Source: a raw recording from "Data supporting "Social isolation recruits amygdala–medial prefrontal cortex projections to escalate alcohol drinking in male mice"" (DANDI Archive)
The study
The authors image neurons of the basolateral amygdala or medial prefrontal cortex in male mice, before or during social isolation, in a cued two-bottle drinking task and a resident-intruder task. They ask how isolation and the amygdala-prefrontal pathway affect alcohol drinking and neural responses to alcohol and social contact.

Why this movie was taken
It is one trial (30 of 30) of many, from a 15% alcohol versus water session before isolation, in freely moving mouse Cohort13b-M3-1; it was not chosen for what it shows. Prelimbic cortex is imaged by one-photon miniscope through a GRIN lens; GCaMP7f brightens when a neuron is active. Left: background-filtered fluorescence. Right: each pixel minus its 25th percentile in this clip, a difference and not dF/F. The clip runs 0 to 59.7 s in 200 frames, about 0.3 s apart, each averaging 3 raw frames, so faster changes are blurred. Cue light at 9.8 s, signalling about a minute of access to both bottles; water lick at 16.2 s; 16 alcohol licks from 39.9 to 41.9 s. Amygdala axon terminals are stimulated optogenetically in this trial, at times not stored. Contrast is fixed; motion and bleaching are uncorrected; the scale is not recorded.

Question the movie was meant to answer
Does activity in prelimbic neurons change around the cue, the licks or terminal stimulation, and if so, where and when?

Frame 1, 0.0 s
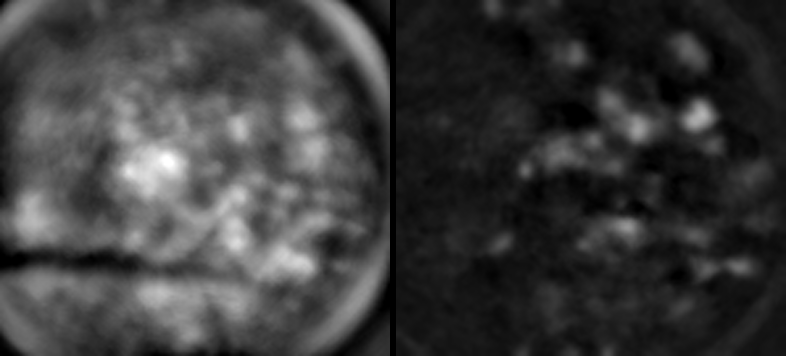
The prelimbic cortex is already active about 10 s before the cue, with a scattered subset of its neurons holding raised calcium. In the baseline-subtracted view, compact, roughly soma-sized spots stand out on one side of the field, the strongest near the lens edge with another close by, while much of the opposite side is quiet. Some tissue there is bright in the filtered view but nearly absent after subtraction, so its fluorescence is steady, perhaps from dense expression or out-of-focus cells and neuropil. The dark band crossing the tissue is probably a blood vessel absorbing light.

Prelimbic pyramidal cells and local interneurons form recurrent circuits that, in other work, help weigh cues, reward and action. Amygdala axons excite both classes, so stimulating their terminals could raise some cells' firing and, through interneurons, suppress others. Spikes admit calcium, which GCaMP7f reports with a decay that outlasts them, so these glows may reflect firing just before the clip began.

The trial asks whether this pattern shifts around the cue, water lick, alcohol bout or stimulation. With untimed stimulation and uncorrected motion, one frame establishes only a sparse, uneven starting state; its cause is unknown, and broader hazy patches may combine several cells.

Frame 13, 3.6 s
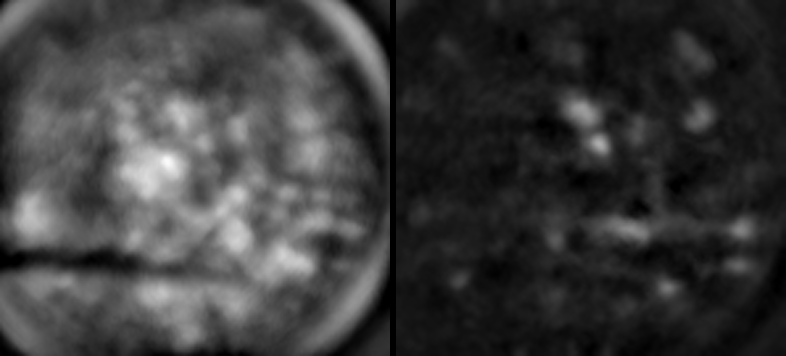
The prelimbic network changes which cells are active while its overall activity stays sparse, and this happens before the cue. The cell near the lens edge that was strongest at the start fades smoothly but keeps about half its rise after 3.6 s. That is slower than GCaMP7f usually decays after a brief burst, so its firing probably tapered off rather than stopping abruptly.

Meanwhile two neighbouring central cells brighten, the larger from about 1.2 s and the smaller from about 1.8 s. The smaller peaks near 3.0 s and begins to dim, while the larger is still rising. The hazy patch beside them fades as the compact cell at its margin emerges, which supports the idea that it mixes several sources. A cell beyond the vessel lights by 1.2 s and has lost roughly half its rise by 3.6 s.

These staggered rises and falls suit ongoing recurrent activity better than one shared pulse, though untimed terminal stimulation could contribute. The faint streak alongside the vessel is probably neuropil or a process, because the field as a whole barely moves here.

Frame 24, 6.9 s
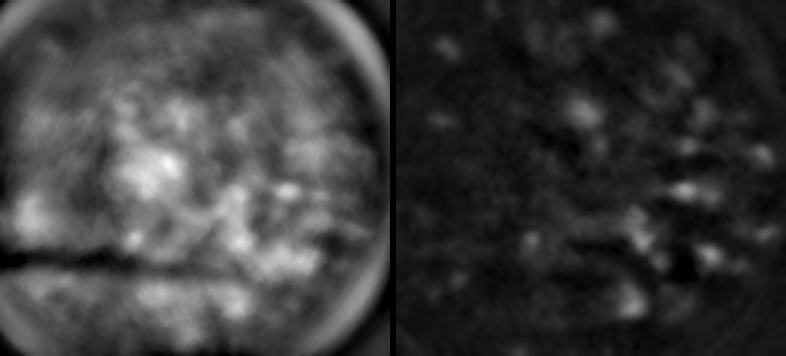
The prelimbic network keeps passing activity between different small groups of cells, still before the cue. The larger central cell, which was rising at 3.6 s, peaks near 4.2 s and then declines slowly, while its smaller neighbour has nearly faded by 6.9 s, so their firing overlaps without matching. A distant cell on the quieter side brightens by 4.2 s, then fades over seconds. Toward the lens edge, another goes from faint to strong between 4.2 and 4.8 s, the fast rise and slower fall expected of a spike burst reported by GCaMP7f.

After about 5.4 s the changes concentrate near the end of the vessel, where compact spots replace the earlier streak. Some are probably newly active cells, but adjacent bright and dark patches, plus dark lines along the vessel by 6.3 s, suggest that tissue also shifted. The dark patches therefore cannot be read as inhibition. Spontaneous or movement-related activity fits; terminal stimulation remains possible.

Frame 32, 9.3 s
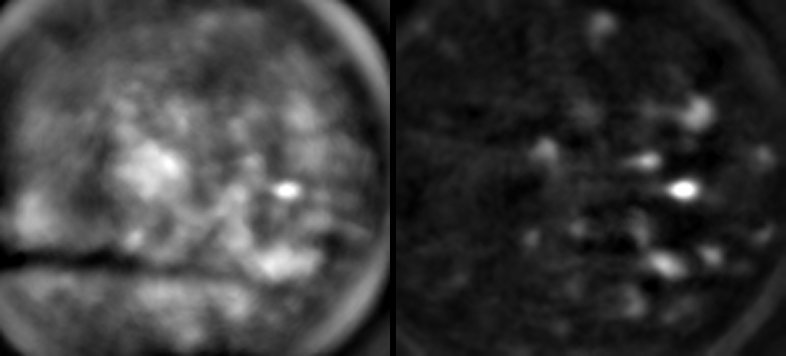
Prelimbic activity builds into a stronger but still sparse pattern before the 9.8 s cue, so none of it can be a response to the cue light. One neuron between the field centre and lens edge brightens progressively from 6.9 to about 8.4 s, then stays at the display limit. A rise this long suggests repeated or accelerating firing, with calcium adding up across spikes, rather than one brief burst.

Its compact neighbour starts later, faint at 7.8 s and still rising at 9.3 s. A cell near the vessel's end climbs until about 9.0 s, while a smaller one appears by 7.8 s and soon dims. Between 8.4 and 9.0 s a source toward the lens edge and a central cell brighten together, perhaps from shared input. The lens-edge source lies where the cell strongest at 0 s had faded, so that cell is probably firing again. The earlier central cell keeps fading.

These sources brighten largely in place, favouring activity over tissue shift here. Movement, waiting for the trial or terminal stimulation could drive them.

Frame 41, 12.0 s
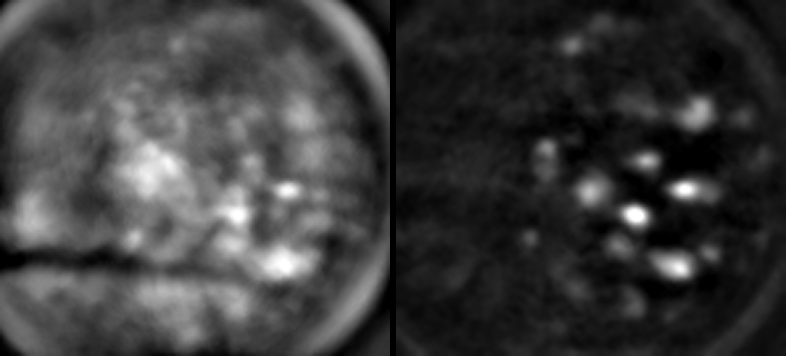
After the cue at 9.8 s, the prelimbic network adds new active neurons to those already firing. One neuron between the earlier bright pair and the vessel's end is barely visible at 10.2 s, clear by 10.8 s and at the display limit by about 11.4 s, suggesting a strong burst or sustained firing. A broader, perhaps deeper source beside it starts around 10.8 s and is still climbing at 12.0 s, and a smaller source nearer the vessel follows.

At the vessel's end, activity passes between two adjacent cells: the one that climbed before the cue declines after 9.0 s, while its neighbour toward the lens edge rises and overtakes it by about 10.8 s. The compact neighbour of the saturated neuron peaks near 10.2 s and then declines, but its rise began before the cue. The response is therefore selective and staggered, not field-wide.

Cue-driven recruitment, orienting or approach, and terminal stimulation all fit, but similar turnover preceded the cue. A brief streak along the vessel at 10.2 s coincides with a small tissue displacement, perhaps as the mouse moved. The deepening dark gaps may come from background filtering, so they do not establish inhibition.

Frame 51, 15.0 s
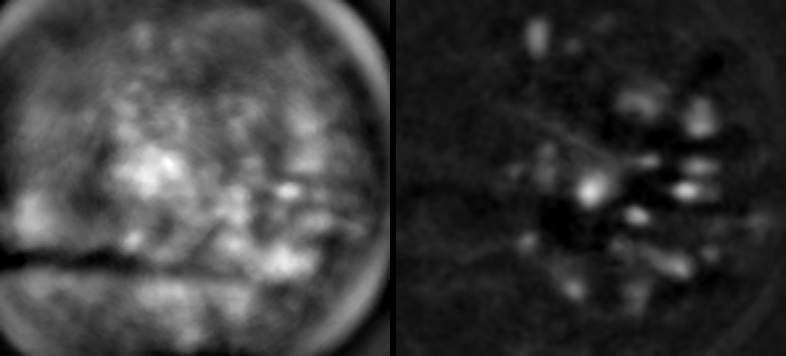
The prelimbic network hands activity from the cells recruited around the cue to a different set, all before the 16.2 s water lick. The neuron that reached the display limit after the cue dims steadily from 12.0 to 15.0 s, as do the longer-active bright neuron and the cell at the vessel's end. Their parallel, gradual decline suggests that firing tapers as a shared drive weakens, with calcium clearance smoothing the fall. Bleaching alone cannot explain it, because other cells brighten.

On the quieter side, a cell appears by 13.5 s, is strong by 14.1 s and persists. A source beside the longer-active neuron emerges by 14.1 s, and a hazy one toward the lens edge strengthens by 15.0 s. A cell beyond the vessel rises more slowly. This staggered recruitment could accompany approach to the bottle, though stimulation or spontaneous turnover also fits.

The broad central source dips slightly around 13.8 s, then becomes brighter and more compact by 15.0 s. The field as a whole hardly moves then, so this is probably renewed firing. The faint oblique line beside it remains unexplained, perhaps a process or neuropil.

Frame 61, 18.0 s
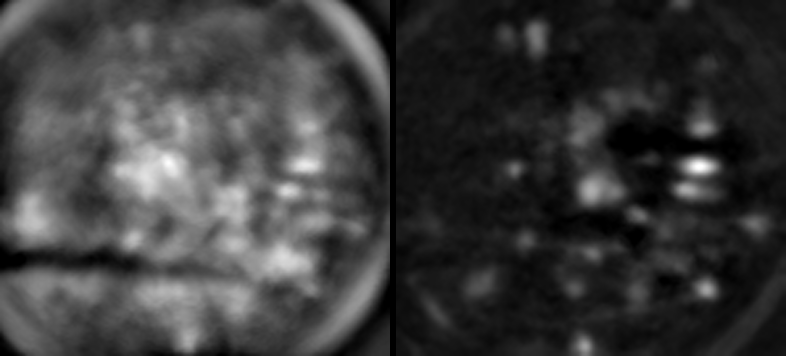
Around the 16.2 s water lick, one prelimbic neuron becomes strongly active while most cells lit earlier decline. This cell, which emerged beside the longer-active neuron before 15.0 s, rises in two steps: it levels off at 15.6 to 15.9 s, climbs steeply again from 16.2 s, reaches the display limit by about 17.1 s and eases slightly by 18.0 s. Its onset precedes the lick, which fits approach or lick preparation, but the second climb begins within about 0.3 s of tongue contact, so a response to water or to licking could add to it. Terminal stimulation also remains possible, and one lick cannot separate them.

The broad central source dims after 15.6 s while a neighbour at its flank becomes distinct, supporting mixed sources there. The cells near the vessel's end keep fading, but a compact cell farther toward the lens edge rises from 17.1 to 18.0 s, after the lick.

Several faint sources beyond the vessel appear around 16.5 s together with a rim arc. The field is displaced briefly at 15.6 to 15.9 s but is back in place by then, so these are probably weakly active cells.

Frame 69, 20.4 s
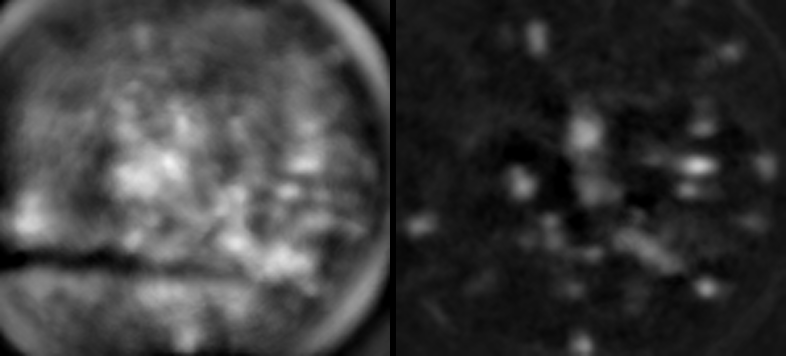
About 2 to 4 s after the water lick, prelimbic activity moves to another small set of cells as the lick-period set winds down. The strongest neuron dims gradually but remains the brightest, its neighbour falls further, and the broad central source fades, as expected if firing tapers while calcium clears.

The broad haze beside that source persists until about 19.5 s, then a compact source stands out within it by 20.1 s, suggesting that one cell there begins firing strongly. On the quieter side, a cell emerges at 19.5 s and is strong by 20.1 s, offset from the spot that faded earlier, so it is probably a different neuron. A cell at the far edge of the quieter side joins at about 20.1 s. It sits over steadily bright tissue, but its rise is several times larger than the slight displacement could produce. The near-simultaneous rises could reflect shared input during movement or disengagement from the bottle, terminal stimulation or chance overlap.

Near the vessel's end, a compact spot becomes an oblique band by 20.1 s, probably neighbouring cells or a process.

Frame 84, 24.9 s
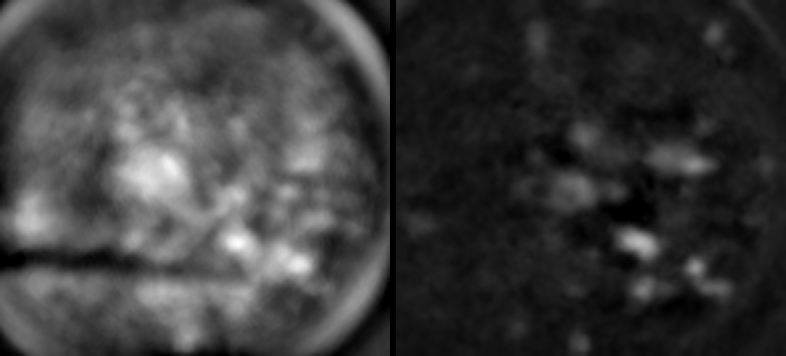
Prelimbic activity concentrates near the vessel's end, 4 to 9 s after the water lick and with no licking, while the sources that rose around 20 s wind down. The oblique band gives way to a compact, curved source that strengthens to about 23.4 s and then eases, suggesting sustained firing in one cell or two touching ones. A separate spot toward the lens edge is clear by 21.9 s, peaks near 22.8 s and dims sooner. This supports neighbouring cells with different firing over a single process.

The central cell peaks near 21.0 s and decays over several seconds, and the lick-period neuron keeps fading. From about 24.0 s, broader sources beside the latter and in the centre strengthen, probably deeper cells or local neuropil.

The cell at the far quieter-side edge peaks near 21.0 s and loses half its rise in about 2 s, while its neighbour on that side also fades. These smooth falls look like ordinary calcium decay after a burst, not tissue slipping back into place. Ongoing turnover, movement or terminal stimulation could drive the rest.

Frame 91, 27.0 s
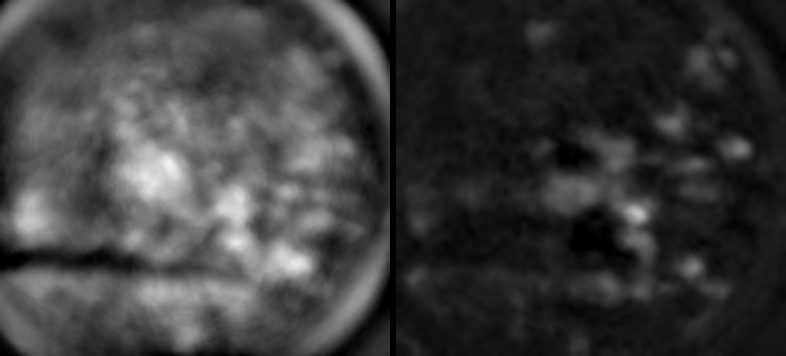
The prelimbic network brings back a neuron it used just after the cue, about 9 to 11 s after the water lick and well before the alcohol bout. A neuron between the curved source and the field centre is barely distinguishable at 26.4 s, faint at 26.7 s and the brightest by 27.0 s, a rise abrupt enough for a strong spike burst. It lies within about an eighth of a cell width of the neuron that reached the display limit at 11.4 s, so it is probably that cell firing again, now with no cue. The curved source beside it dims throughout, as does the lick-period neuron with its broader neighbour, so their firing has probably tapered.

Two cells toward the lens edge emerge by about 26.4 s and strengthen alongside this neuron, which could reflect shared input. In the centre, one source gives way to an adjacent one from 25.2 s, while the broad source holds and then flattens by 27.0 s.

The field hardly moves, so tissue shift does not explain the steep rise. With no lick here, movement, ongoing turnover or terminal stimulation remain candidates. The neuron fills a formerly dark gap while another deepens nearby, so the gaps still do not establish inhibition.

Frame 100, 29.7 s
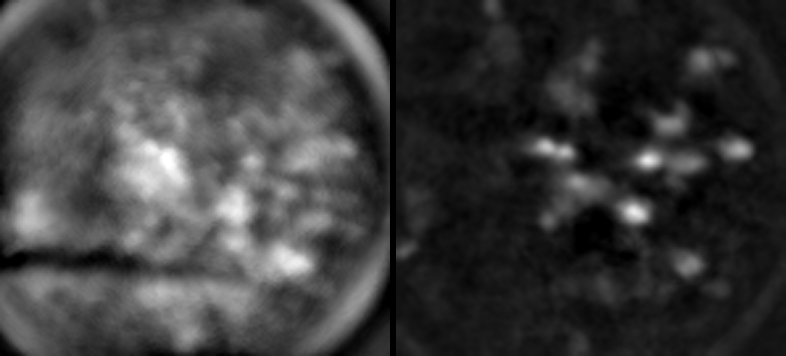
The prelimbic network reassembles much of the group that was active around the cue, 11 to 13.5 s after the water lick and still about 10 s before the alcohol bout. The neuron that returned at 27.0 s reaches the display limit by 27.6 s, stays there past 28.2 s and is easing by 29.4 s, so it probably kept firing for a second or so. The curved source beside it fades almost completely.

Three other cue-period sites relight. The second cell of the pair at the vessel's end peaks by 27.9 s, a cell beyond the broad central source appears by 27.6 s and strengthens gradually, and the compact neighbour nearer the lens edge climbs from faint at 27.6 s to strong by 29.4 s. The neuron that dominated before the cue and the lens-edge cell stay dim, and the order differs from that at the cue, so a shared input to part of one ensemble fits better than a fixed sequence. A further cell joins beside the central one by 29.4 s, partly filling a former dark gap.

No cue or lick accompanies this return. Movement, position, terminal stimulation or spontaneous recurrence could drive it. A few hazy patches also appear around 29.4 s, probably out-of-focus cells or neuropil.

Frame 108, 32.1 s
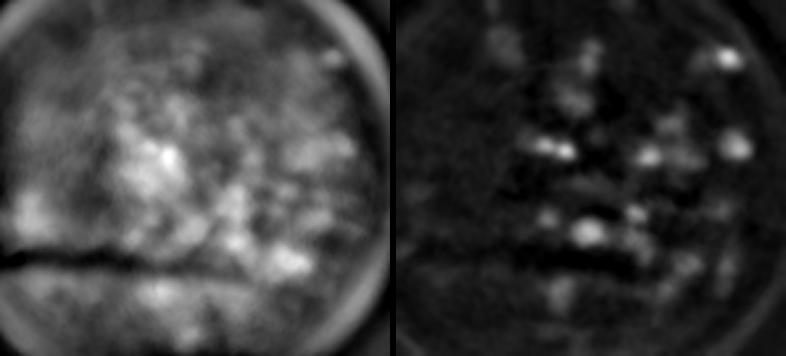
The prelimbic network moves activity into a cell beside the vessel and another at the far lens edge, about 8 s before the alcohol bout. The vessel-side cell occupies the formerly dark gap, is faint by 30.6 s and climbs steadily through 32.1 s. This slow build-up suggests repeated spiking, with calcium adding up. The lens-edge cell strengthens over the same period while its neighbour fades, so the two are separate sources.

The neuron that rose abruptly at 27.0 s dims smoothly throughout, and the broad central source nearly vanishes, consistent with tapering firing and calcium clearance. One of the paired central cells peaks around 30.6 to 31.2 s, then eases.

The vessel becomes a dark band in the subtracted view from about 31.2 s as hazy patches appear around it, so tissue shift probably contributes there. The new cell was visible earlier and stays compact, favouring real activity. Without a lick, movement, ongoing turnover or terminal stimulation could drive these overlapping rises.

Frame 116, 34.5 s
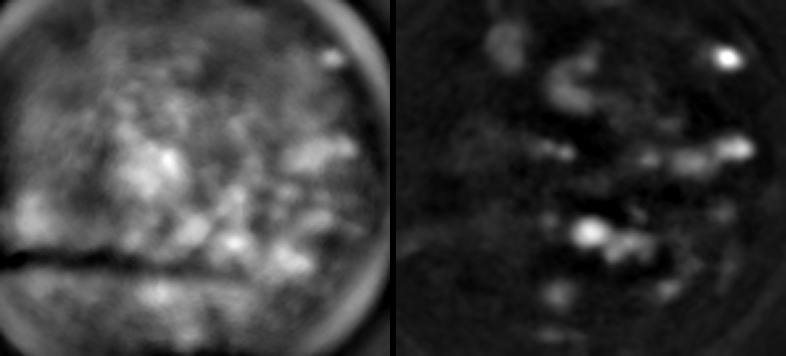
The prelimbic network sustains firing in the vessel-side cell and the far lens-edge cell while drawing in neighbours, 5 to 8 s before the alcohol bout. The vessel-side cell keeps climbing, reaches its peak around 33.3 to 33.6 s and has eased only slightly by 34.5 s, so the slow build-up looks like repeated spiking that is now levelling off. The far lens-edge cell climbs just as slowly to the display limit by about 34 s. The source beside the vessel-side cell strengthens by 33.0 s, and another emerges between the two by 34.2 s, probably a separate neuron joining in.

The cell at the lens edge nearest the central row peaks around 33.3 s, then eases as the broader source next to it strengthens, while the paired central cells dim. On the quieter side, a broad curved source brightens by 33.0 s and holds, and a hazy patch builds more slowly. Both are probably deeper cells or neuropil.

The dark vessel band fades by about 33 s, supporting a transient tissue shift; the vessel-side cell outlasts it, favouring real activity. Approach to the bottle, ongoing turnover or terminal stimulation all remain possible.

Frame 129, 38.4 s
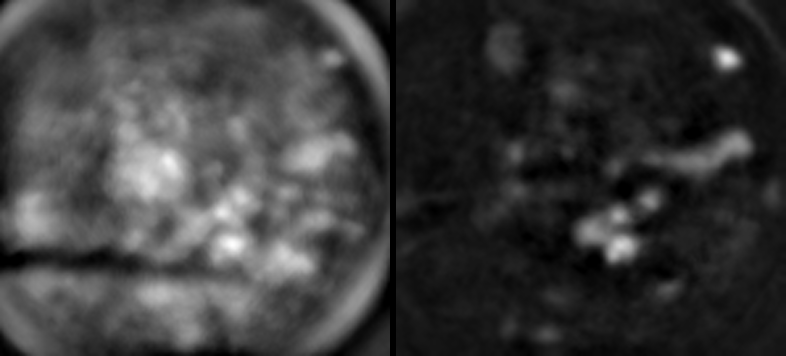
The prelimbic network passes activity from the vessel-side cell to its immediate neighbours, 1.5 to 5.4 s before the first alcohol lick. The vessel-side cell dims throughout while the neuron touching it strengthens to about 37.2 s and then eases slightly. Their opposite courses confirm separate sources and are hard to explain by bleaching or a field-wide change. Two compact cells then join in sequence: one is faint at 36.6 s and clear by 37.2 s, and another between it and the pair stands out by 38.4 s. Local recurrent excitation could link such neighbours, as could shared input during approach to the bottle or terminal stimulation.

The far lens-edge cell dips near 36.3 s, rebounds by 37.2 s and eases by 38.4 s, suggesting renewed bursts on top of continued firing. The broad curved source and paired central cells fade. The row nearer the lens edge merges into a thin band by 38.4 s. The field moves too little to produce it, so overlapping dimming cells or a process is more likely.

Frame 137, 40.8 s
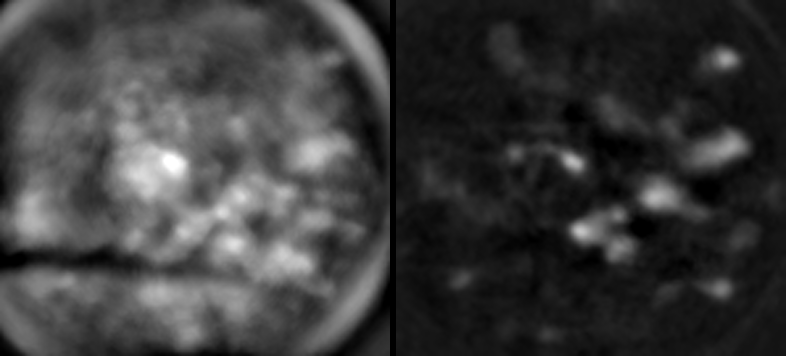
The prelimbic network recruits new cells as the alcohol bout begins at 39.9 s, though some were rising before the first lick. A compact neuron at the edge of the steadily bright central tissue is faint by 39.3 s and strengthens through 40.8 s. This fits firing that starts during approach and continues into licking. A spot toward the lens edge beyond the vessel's end follows a similar course.

The outermost of the small cells near the vessel's end changes little until the first lick, then becomes brighter and broader by 40.5 s. The cell or a neighbour may be responding to tongue contact, taste or lick movements. In the adjacent pair, one member dims while a compact source at the other's margin grows, probably reactivation or a separate cell.

Terminal stimulation could also drive these rises. The field is displaced by only about 2 to 3% of a cell width here. Such a shift could add faint edges to the thin arc beside the central neuron and to the oblique tail, but not most of their brightness, so processes or overlapping cells are likely too. The shortening lens-edge band supports overlapping sources over a single process.

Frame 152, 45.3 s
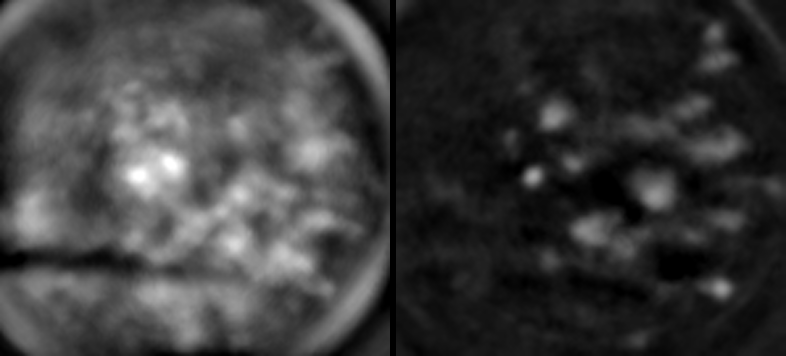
The prelimbic network passes activity between neighbouring neurons as the alcohol bout ends at 41.9 s. The compact neuron recruited before the first lick is brightest around 41.4 to 42.3 s, then dims steadily, as expected if firing tapers near the end of licking. Another compact cell, across the steadily bright central tissue, is faint by 41.4 s, clear by 42.3 s and strongest around 43.2 to 43.8 s. It also stands out in the filtered view, favouring real firing. A broader cell on the quieter side follows, visible by 42.3 s and fullest near 43.8 s, and the spot beyond the vessel's end rises again to a peak near 44.1 s.

These late peaks could reflect taste, swallowing or leaving the spout; swallowed alcohol would normally take minutes to affect the brain. Terminal stimulation remains possible. The source toward the lens edge enlarges by 42.3 s, then slowly dims, while the group near the vessel's end blurs and weakens.

The central arc vanishes by 43.2 s as a small tissue displacement, greatest near 42 s, reverses. By 45.3 s, dim patches toward the lens edge appear with the field back in place, so they are probably weakly active or deeper cells.

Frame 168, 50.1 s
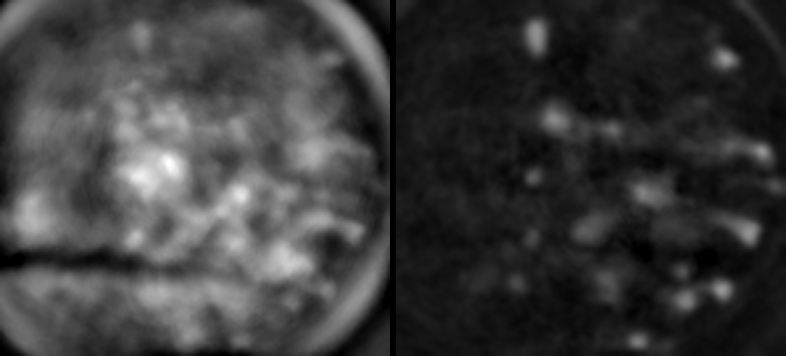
The prelimbic network moves activity to cells at the margins of the field 3 to 8 s after the last alcohol lick, while the cells active around the bout wind down. The compact cell across the steadily bright tissue and the broad quieter-side cell both dim gradually, consistent with tapering firing and calcium clearance. A cell far out on the quieter side is absent at 47.7 s, clear by 48.6 s and still strong at 50.1 s. It occupies the same site as the quieter-side cell that lit from 13.5 s, before the water lick, so it is probably that neuron active again without a lick.

Beyond the vessel's end, a small cell strengthens by 46.8 s and persists, and a compact one joins by 50.1 s. Toward the lens edge, one source strengthens by 46.2 s, becomes a wedge extending outward by 47.7 s and eases after 49.2 s. Another hazy source gives way to an outer spot. The field as a whole moves too little to explain these outward changes, and a nearby compact cell stays in place, so neighbouring cells are likelier than local deformation.

This late recruitment could reflect moving from the spout, terminal stimulation or ongoing turnover. The refilling dark gap again need not mean released inhibition.

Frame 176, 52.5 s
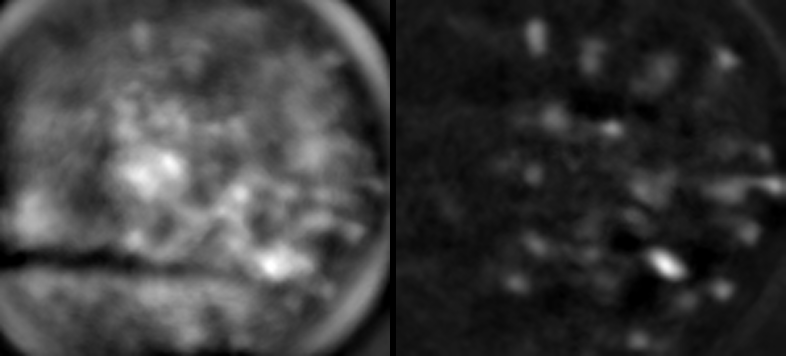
The prelimbic network concentrates its strongest activity in a pair of adjacent cells near the vessel's end, 8 to 10.6 s after the last alcohol lick. Only a small spot is visible there at 50.1 s. It brightens by 50.4 s, a second lobe joins it by 51.0 s, and the merged, elongated source climbs steadily to about the display limit by 52.5 s. Its brightest part moves to the second lobe. The two lobes match the sites of the adjacent cells that peaked separately before and after the cue, so one neuron probably overtakes another here, in the reverse of their cue-time order. The sustained rise suggests repeated spiking, and its clear brightening in the filtered view supports real activity.

The two compact cells nearby dim, as does the wedge toward the lens edge. A central cell strengthens by 51.0 s and holds, while two hazier sources on the quieter side emerge by 52.2 s. A streak and an adjoining patch at the lens edge also brighten, more than the slight displacement of the field could produce.

With no recorded lick, movement, terminal stimulation or ongoing turnover could drive this recruitment.

